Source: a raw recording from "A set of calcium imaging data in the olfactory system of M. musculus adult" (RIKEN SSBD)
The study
In vivo two-photon GCaMP imaging of the adult mouse olfactory system, from sensory neurons to mitral/tufted (M/T) cells, comparing activity during nasal airflow and during odors at several dilutions.

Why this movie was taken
One of many recordings in the collection, not chosen for what it shows. It films the olfactory bulb of a living, tracheotomized mouse; GCaMP3 (brighter when calcium rises) is in M/T cells, inferred to be dendrites in glomeruli. Artificial sniffing, about 0.6 s per cycle (inferred). Odor 'Hex' (hexanoic acid or hexanal, read from the file label) at 1:100 for 12 s; onset near 55 s is inferred from signal timing in sampled trials, not recorded. Both panels show the same 453 x 24 µm strip. Top: gray fluorescence, lightly smoothed. Bottom: dF/F against the 48-53 s mean, blurred 4 µm: black no change, red +30%, yellow +80%, white +150% or more, blue -25%, cyan -50%. 272 frames, 0.103 s apart, each the mean of 3 scans, from 48.0 to 75.8 s of an 81 s recording. No motion or bleaching correction; the strip is narrow, so drift or focus shifts can mimic signal changes.

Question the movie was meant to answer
Does M/T calcium change around the odor period or with the sniff cycle, and if so where and when?

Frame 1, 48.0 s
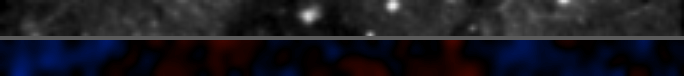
Mitral and tufted (M/T) cells are the output neurons of the olfactory bulb. Each normally sends a primary dendrite into a single glomerulus, where axons of sensory neurons sharing one odorant receptor excite it with glutamate, while periglomerular and short-axon cells restrain it. Spikes and synaptic input admit calcium, which GCaMP3 reports with a lag of some tenths of a second. Sensory neurons can also respond to airflow itself, so artificial sniffing through the nose may drive M/T cells rhythmically before any odor arrives. The experiment asks how adding Hex changes that activity.

Here the bulb is in its pre-odor state. Finely textured neuropil, probably dendritic tufts in glomeruli, lies on either side of a darker, sparsely labelled zone, perhaps a gap between glomeruli. The few compact bright profiles could be small somata, dendrites cut in cross-section, or cells with high resting calcium or strong expression; brightness alone does not show firing. Calcium sits close to baseline, with weak patches slightly below the mean toward both ends and slightly above it between them. Those patches could reflect different sniff-locked phases in neighbouring glomeruli, spontaneous activity, noise or slight tissue movement; one frame cannot separate these.

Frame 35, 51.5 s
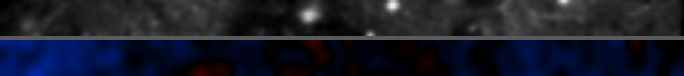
M/T dendrites already follow the artificial sniffs before any odor arrives. Calcium in the left-hand neuropil rises and falls about once every 0.6 s, swinging roughly 6-10% to either side of its mean. The right-hand neuropil does the same more weakly, by about 4-5%, and nearly in step with the left. The sparse zone and the middle neuropil barely take part, so the rhythm belongs to particular glomeruli, not to the whole strip.

Sensory neurons respond to airflow pressure as well as to odor, and this is thought to drive much of the respiration-locked activity of the bulb [PMC8007577]; M/T calcium also locks to sniffs without added odor in anesthetized mice [PMC7378796]. Each inhalation therefore probably sends a small excitatory volley into these tufts, though traces of odor in the air could do the same.

The compact bright profiles neither shift nor flicker measurably with the rhythm, which makes sniff-linked tissue movement an unlikely main cause. No sustained calcium rise accompanies it.

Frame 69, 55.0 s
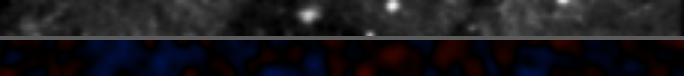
The M/T cells keep following airflow and show no odor response by 55.0 s, which fits an inferred onset only now due and GCaMP3's lag. The 0.6 s calcium rhythm continues in both end regions, with swings of up to about 12% at the far left, 4-9% beside it and about 5% on the right. Its size does not build toward odor time.

The far-left neuropil now peaks slightly less than 0.1 s after the neuropil just beside it, and its cycle average also wanders slowly, rising at 52.5-53.2 s and dipping near 54.5 s. The left-hand region therefore probably contains at least two compartments, perhaps tufts of different glomeruli whose sensory axons respond to airflow at different latencies.

The right-hand tufts still rise with the left-hand ones, within a few hundredths of a second, so before odor the two ends share one sniff phase. The slow far-left wander could be spontaneous activity or a small focus change. The compact bright profiles show no lasting change.

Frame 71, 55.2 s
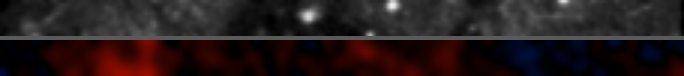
M/T dendrites in the left-hand neuropil receive a sudden, shared excitatory input here. Their calcium dips to about 7% below its mean at 55.1 s, an ordinary sniff trough, then by 55.2 s jumps to about 11% above it on average and 15-20% in the brightest part. That step of about 18% in 0.1 s is more than twice the largest pre-odor step in these tufts, so this volley from sensory axons is stronger than airflow alone had been giving.

The compartment beside the far left rises most while the extreme left edge stays near baseline, which supports the earlier idea of separate compartments. The middle neuropil, right of the sparse zone, rises more weakly, to about 5%, and the right-hand neuropil stays slightly below its mean, so the input is not uniform across the strip.

The jump arrives when the next sniff-linked rise was due, so Hex probably came in with this inhalation. The compact profiles hold position, arguing against a large sideways shift, though a small focus change could contribute.

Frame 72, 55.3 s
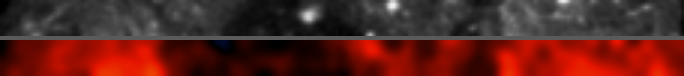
M/T dendrites in the right-hand neuropil now join the activation, about 0.1 s after those on the left. Their calcium signal goes from slightly below its mean at 55.2 s to roughly 20-30% above it. The left-hand tufts climb further, to about 28% on average and 36% at their strongest, and the extreme left edge rises too, so its quiet a frame ago reflected a later or slower rise, not absence of input.

Sensory axons probably excite these glomeruli within one inhalation but at different latencies, perhaps because their receptors differ in sensitivity or local inhibition holds some tufts back. GCaMP3's slow rise could also make a weaker early input look late.

The sparse zone stays near baseline, as expected where few labelled dendrites lie, and the compact profiles keep their place; both argue against a uniform brightness change or large sideways shift, though not a small focus shift. Both ends are now well beyond any pre-odor sniff peak, which favours Hex over airflow alone.

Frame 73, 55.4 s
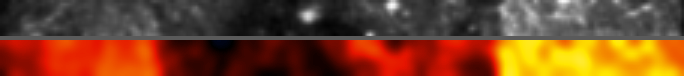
M/T dendrites in the right-hand neuropil now receive the strongest drive in the strip. Their calcium signal roughly triples its rise in 0.1 s, from about 25% to about 75% above the mean and up to 90% in places, with the far right end lagging at about 50-65%. The left-hand tufts still climb, from about 28% to 41%, but more slowly, so the later starter has overtaken the earlier one. This weakens my earlier suggestion that a weaker input only looked late; a real difference in latency, from the sensory axons or local inhibition, now seems likelier.

The response stops abruptly at the left edge of this neuropil, as expected if the tufts share one glomerulus and its receptor-specific axons. The sparse zone barely changes, so a focus shift is an unlikely main cause.

Hex is now much the better explanation: before odor, airflow moved calcium in these tufts by only about 5% to either side of the mean on each sniff, and a single inhalation has now moved it some fifteen times as far.

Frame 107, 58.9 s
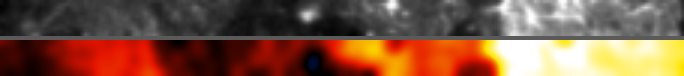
M/T dendrites in the right-hand neuropil hold a strong odor response across several sniffs, while calcium in every responding region still rises and falls with each one. The right-hand signal passes the display's 150% ceiling by 55.7 s; the fluorescence itself peaks near 200% at about 56 s and is already sinking by 57-58 s, fastest toward the far right. The middle neuropil settles into swings between about 35% and 60%. The inner left-hand tufts peak near 50% at 56.0 s, and by 58.9 s their peaks have fallen to about 35% and their troughs to 10-15%. The far left swings between about 5% and 20%.

Hex also changes timing. The two ends shared one sniff phase before odor, but now the right-hand tufts peak about 0.1 s after the left at 56 s and 0.2 s after by 58.5 s. Slower sensory drive or inhibition early in the sniff could delay them.

Adaptation of sensory neurons is a good candidate for the fading; bleaching would not fade regions so unequally. The isolated compact profile in the sparse zone never joins in.

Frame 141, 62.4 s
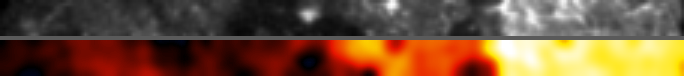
Under continuing Hex, which should still be on if the inferred onset is right, M/T dendrites fade to different degrees while following every sniff. The inner left-hand tufts change least here: averaged over a sniff their calcium slips only from about 25% to 22%, swinging between roughly 10% and 35% each cycle. The middle neuropil strengthens, from an average near 47% to about 55%. The strongest, right-hand tufts decline most, to cycle averages near 120%, and about 100% toward the far right.

The timing difference keeps growing, so that the right-hand tufts now peak almost 0.3 s, nearly half a sniff, after the inner left ones. The two ends therefore alternate, and a glance at any single moment can make either look weak.

Opposite trends in neighbouring glomeruli argue against uniform bleaching. In other mice, glutamate input to M/T dendrites can itself adapt, persist or facilitate over successive sniffs, depending on glomerulus and odor [PMC8059884], so differences in sensory drive may suffice; lateral inhibition is also possible. GCaMP3 near saturation could hide some decline in the strongest tufts.

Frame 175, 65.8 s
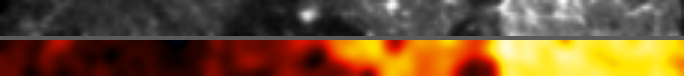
M/T dendrites everywhere in the responding neuropil keep answering each sniff of Hex, the left-hand ones more weakly. Their calcium average eases from about 22% to 17% above the mean, but each sniff still lifts it to about 25% from troughs near 5-10%, so the response is reduced, not lost.

The middle neuropil holds a cycle average of about 50-60%. The strongest tufts fall from about 120% to 90%, and toward the far right from about 100% to 75%, while their sniff-by-sniff swing grows larger. They peak 0.3 s after the inner left tufts, about half a cycle, so the two ends are in opposite phase. The growing swing may mean that GCaMP3 is leaving saturation, or that the steady part of the input is fading faster than the sniff-driven part.

The continuing cycles show that odor-laden air still drives the sensory axons, so loss of delivery alone is unlikely to explain the decline; receptor adaptation is likelier, since in mice it accounts for much glomerular habituation to prolonged odor [PMC4585128]. The sharp edge of the strongest glomerulus and the dark patch beside it, perhaps a vessel or interglomerular gap, hold position.

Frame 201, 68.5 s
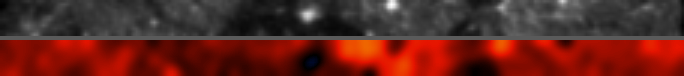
M/T dendrites lose most of their odor-driven calcium here, probably because Hex stops reaching the sensory axons; the inferred offset falls near 67 s. The strongest tufts fall in steps, one per sniff: their peaks are about 95-105% up to 67.1 s, then 71% at 67.7 s and 39% at 68.3 s, with about 20% left by 68.5 s. The middle neuropil still reaches about 65% at 67.5 s, drops below 40% by 67.8 s and ends near 30%, above the formerly stronger glomerulus.

One group does the opposite. The neuropil between the inner left tufts and the sparse zone, which averaged only 8% during Hex, climbs from 67.2 s to about 20% by 67.6 s and stays near 17% until 68.2 s. The far left also strengthens, peaking near 28% at 68.1 s. These are off-type responses, rising as the odor ends. Release from inhibition imposed by the strongly driven glomeruli could cause them, or a receptor better driven as Hex becomes dilute; both are guesses.

The inner left-hand tufts keep their sniff rhythm, peaking near 20%. The compact profiles hold position, so sideways drift is unlikely.

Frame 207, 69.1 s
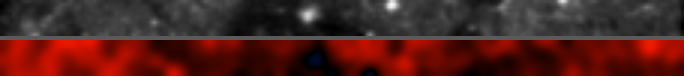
M/T dendrites at the two ends of the strip follow one sniff in different phases. Inner left-hand tufts peak near 19% above their mean at 68.6 s, sink to about 6% by 68.9 s and return to 19% by 69.1 s, with the far left about 0.1 s behind and slightly stronger. Right-hand tufts dip to about 13% at 68.6-68.7 s, peak near 22% at 68.9 s and fall to 10% by 69.1 s.

The alternation built up under Hex and now survives its inferred end, when the right-hand signal is small, so it is unlikely to come from GCaMP3 saturation. Airflow, perhaps with residual Hex, probably drives these glomeruli at different latencies, and inhibition outlasting the odor could hold the right-hand tufts back early in each sniff. A rhythmic tilt of the tissue is unlikely, since the phase relation changed with odor and the compact profiles do not move with the sniffs.

The middle neuropil declines fairly smoothly, from about 29% to 16%, as expected if its odor input has ended and calcium is clearing.

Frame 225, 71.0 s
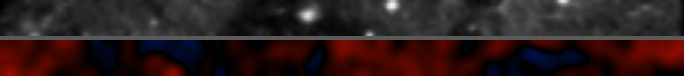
M/T dendrites at the two ends keep alternating while the odor response drains away. The inner left-hand tufts are high at 69.1, 69.7 and 70.4 s and low between, as the right-hand tufts do the reverse, with peaks near 18% at 69.5 s, 14% at 70.2 s and 9% at 70.7 s. The rhythm keeps the 0.6 s period of the sniffs, which fits airflow, perhaps with lingering Hex, driving glomeruli at different latencies.

Beneath this rhythm, calcium is sinking. The inner left-hand tufts reach about 6% below their pre-odor mean in the trough at 70.7 s, and the right-hand tufts touch baseline at 71.0 s. Post-odor inhibition or adapted sensory axons could cause the left-hand undershoot, as could focus drift. The far-left compartment behaves differently: it holds peaks of about 23-26% until 70.5 s, as high as at any time under Hex, before starting to fall. The middle neuropil drops to about 10%, interrupted by a brief rise to about 20% at 70.6 s, so recovery is not uniform.

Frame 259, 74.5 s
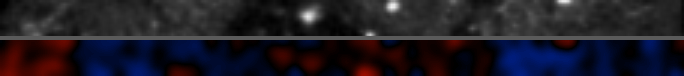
M/T dendrites complete most of their recovery from Hex here, with the strongest responder passing slightly below its pre-odor mean. The right-hand tufts sink to an average about 7% below it, and the far right follows from about 9% above to 3% below. Their sniff rhythm shrinks to a few percent, so these low values are not just sniff troughs. The inner left-hand tufts also sit about 5-6% below their mean, still swinging with each sniff. Post-odor inhibition or adapted sensory axons could hold calcium down.

The middle neuropil subsides slowly, from about 12% to 5-8%, with small sniff-linked ripples. The far-left compartment returns to a cycle average of 7-10%, peaking near 15% on each sniff.

Between about 71.3 and 73 s the tissue shifts by roughly 1 µm across the strip: the isolated compact profile moves, showing loss along one side and gain along the other, and brightens slightly. The shift is slow, so it cannot make the sniff rhythm, but residual signals of a few percent could reflect it.

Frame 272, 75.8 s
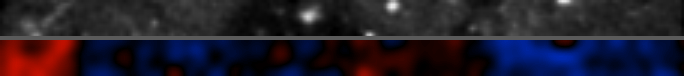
M/T dendrites end the movie without a uniform return to baseline, still following the sniffs. The right-hand tufts, which answered Hex most strongly, sit about 8-10% below their pre-odor mean with only a faint rhythm left. The inner left-hand tufts swing between about 3% and 12% below theirs. Post-odor inhibition or adapted sensory axons could hold calcium down. General bleaching explains this poorly, because the sparse zone and compact profiles have not dimmed to match, but the recent slight tissue shift could contribute.

The far-left compartment keeps its full pre-odor rhythm around a raised average of about 9%: it is high, at 15-19%, at 74.7, 75.3 and 75.8 s and near 2-4% at 74.9-75.0 and 75.6 s. Airflow therefore still drives these tufts on every sniff. The middle neuropil ripples weakly at the same pace, near 10% at 74.7 and 75.2 s, and ends near 4%.

Overall, the odor-period response and the sniff locking are both convincing; the undershoot remains tentative.

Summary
Mitral and tufted (M/T) cells carry odor information out of the olfactory bulb. Sensory axons excite their dendritic tufts in glomeruli, local interneurons restrain them, and GCaMP3 reports the resulting calcium with a lag. From 48 to 55 s the tufts at both ends of the strip already followed the artificial sniffs, with 4-10% swings every 0.6 s, nearly in step. Between 55.1 and 55.2 s the left-hand tufts jumped by about 18%. The right-hand tufts followed at 55.3 s, overtook them by 55.4 s and peaked near 200% at about 56 s. During Hex the regions diverged: averaged over a sniff, the inner left faded from about 36% to 17%, the middle rose slightly to 55-60%, and the right fell to about 90% by 66 s. Every responding region still followed each sniff, but the right-hand tufts came to peak about 0.3 s after the left. From 67.1 s the right-hand signal fell sniff by sniff to 20% by 68.5 s, as expected if Hex ended near 67 s, while a patch beside the sparse zone and the far left rose. By 75.8 s the right and inner left lay slightly below baseline and the far left slightly above.

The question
Yes, to both parts. M/T calcium changes around the odor period: the rise starts at 55.2 s on the left, reaches the right at 55.3 s, persists for about 12 s and falls between 67.1 and 68.5 s. Frames at 48.0, 62.4 and 69.1 s show before, during and after. Three other trials of the same odor give the same sequence. Onset was inferred from signal timing, so the match is not independent proof, and there is no blank-air trial.

Calcium also cycles every 0.60 s before, during and after odor, most clearly in the tufts at the two ends, and in the middle mainly during Hex. The compact profiles do not move or flicker with it, and its phase changes with odor, so movement is an unlikely cause. No sniff trace is available, so the phase within the sniff is unknown.

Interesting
1. Hex shifts sniff timing in the strongest glomerulus. Its peaks lag the inner left tufts by about 0.03 s before odor, 0.2 s soon after onset, 0.3 s later, and 0.37 s after odor. Slower sensory drive or inhibition early in the sniff could cause this. Confidence in the shift is high, since it recurs in the other trials and outlasts the large signals; the cause is unknown. Recording sniff pressure, imaging sensory axons alongside M/T dendrites and locally blocking GABA receptors would test it.

2. The neuropil between the inner left tufts and the sparse zone rises from 8% to about 20% as the odor ends, and the far left strengthens too. Release from inhibition or a response to dilute Hex could explain this. Confidence in the event is high, as all four trials show it. Varying odor duration and dilution would separate the causes.

3. Glomeruli fade unequally under constant odor. Sensory adaptation is a good candidate: in other mice, glutamate input to M/T cells adapts or facilitates differently among glomeruli, and M/T suppression mostly mirrored that input [PMC8059884]. Confidence in the fading is high. The late undershoot is less certain: the inner left shows it in all four trials, but the right varies from about -11% to +3%, and the tissue shifted by about 1 µm near 72 s. Longer motion-corrected recordings with blank trials would help.

